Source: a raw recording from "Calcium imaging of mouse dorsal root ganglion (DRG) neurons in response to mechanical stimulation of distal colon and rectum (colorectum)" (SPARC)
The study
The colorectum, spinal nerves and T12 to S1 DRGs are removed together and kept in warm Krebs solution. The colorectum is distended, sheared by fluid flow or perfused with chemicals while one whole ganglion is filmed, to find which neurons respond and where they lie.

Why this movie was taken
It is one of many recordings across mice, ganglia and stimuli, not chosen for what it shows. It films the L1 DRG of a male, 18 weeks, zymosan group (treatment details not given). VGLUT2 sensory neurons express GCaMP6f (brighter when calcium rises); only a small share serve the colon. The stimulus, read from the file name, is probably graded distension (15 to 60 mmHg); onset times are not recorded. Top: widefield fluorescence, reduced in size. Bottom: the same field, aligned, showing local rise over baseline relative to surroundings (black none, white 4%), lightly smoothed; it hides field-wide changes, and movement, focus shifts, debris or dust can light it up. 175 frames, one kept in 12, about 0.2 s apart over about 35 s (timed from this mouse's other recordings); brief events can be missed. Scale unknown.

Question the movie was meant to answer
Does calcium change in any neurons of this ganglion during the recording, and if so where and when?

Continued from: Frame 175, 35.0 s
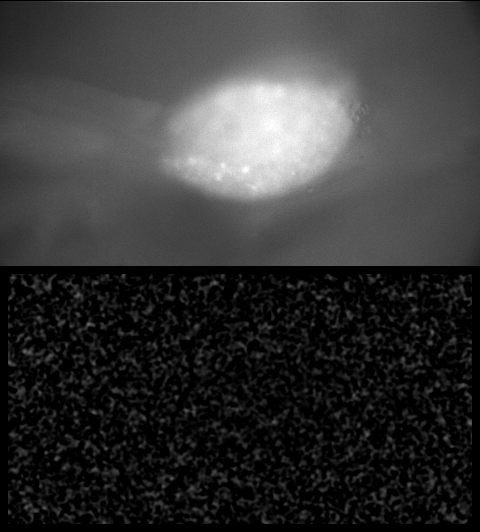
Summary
Sensory neurons in this L1 ganglion carry signals from peripheral endings toward the spinal cord. When spikes invade a soma, calcium enters and GCaMP6f brightens; as calcium is cleared, it dims. Here almost all neurons stayed without detectable activity. One interior neuron was already well above baseline at 0.0 s, dipped near 1.8 s, recovered to nearly 6% by 2.8 s, then faded smoothly from about 3.8 s and was gone by 7.6 s. Repeated firing followed by clearance is the likely cause. A neuron among the small marginal bodies had a brief transient, rising clearly from 16.7 s after weak flickers from about 14 s, peaking at about 5% near 17.6 s and lost by 18.9 s. Both are real calcium signals rather than movement: each site was dark when the ganglion lay in the same position at other times.

The ganglion itself moved in four steps of growing size, from about 5.6, 12.0, 18.4 and 24.8 s, released near 10, 16.6, 23.2 and 29.7 s; the last displaced it by about a tenth of its short axis. Another distension recording of this ganglion, at a different focal level, moves at the same times, and one neuron there fires during all four. The steps are therefore probably the 15, 30, 45 and 60 mmHg distensions, each published as five seconds long (PMC6513768), although pressure was not logged. Crescents and patches beside dark voids come from fixed marks in the optics and report this movement.

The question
Mostly answered. Calcium was raised in one neuron in the ganglion's interior, from before the recording until it faded between 3.8 and 7.6 s; the 0.0 s frame shows it clearly and 13.1 s shows it gone. A second neuron, among the small bright cells along one margin, responded between about 16.7 and 18.9 s, best seen at 17.5 to 17.7 s. A very faint rise at the interior neuron's position at 23.3 to 23.5 s may be a few spikes. The patches at 20.7 and 25.5 s are movement, not recruitment. If movement marks the stimulus, neither clear event is a distension response: the first was more than half faded before the first step, and the second began within about 0.2 s of a release and was recovering when the next step began. Weak, brief or field-wide changes could have been missed, especially during the two large displacements.

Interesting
1. The interior neuron stayed raised for over four seconds with the gut probably unstretched, then was quiet through four probable steps, except perhaps weakly near the end of the third. It could be firing spontaneously, perhaps sensitised by zymosan, or serve another tissue. I am sure of the activity, unsure of its cause. Longer unstimulated recordings in zymosan and control mice, with logged pressure, would separate these.

2. The marginal neuron fired as the second step was released. A response to release is possible, but the other releases brought no clear firing in it. In a fluid-flow recording of this ganglion the same site brightens irregularly, first before the tissue moves, so spontaneous firing is more likely. Repeated releases would test this.

3. The ganglion's movement probably marks the stimulus. In the same ganglion a stretch-following neuron is bright at another focal level but not clearly here, so an apparently quiet recording may only mean that responders are out of focus. I am sure of the movement and its shared timing, less sure of the pressures. A synchronised pressure trace and imaging through depth would settle both.

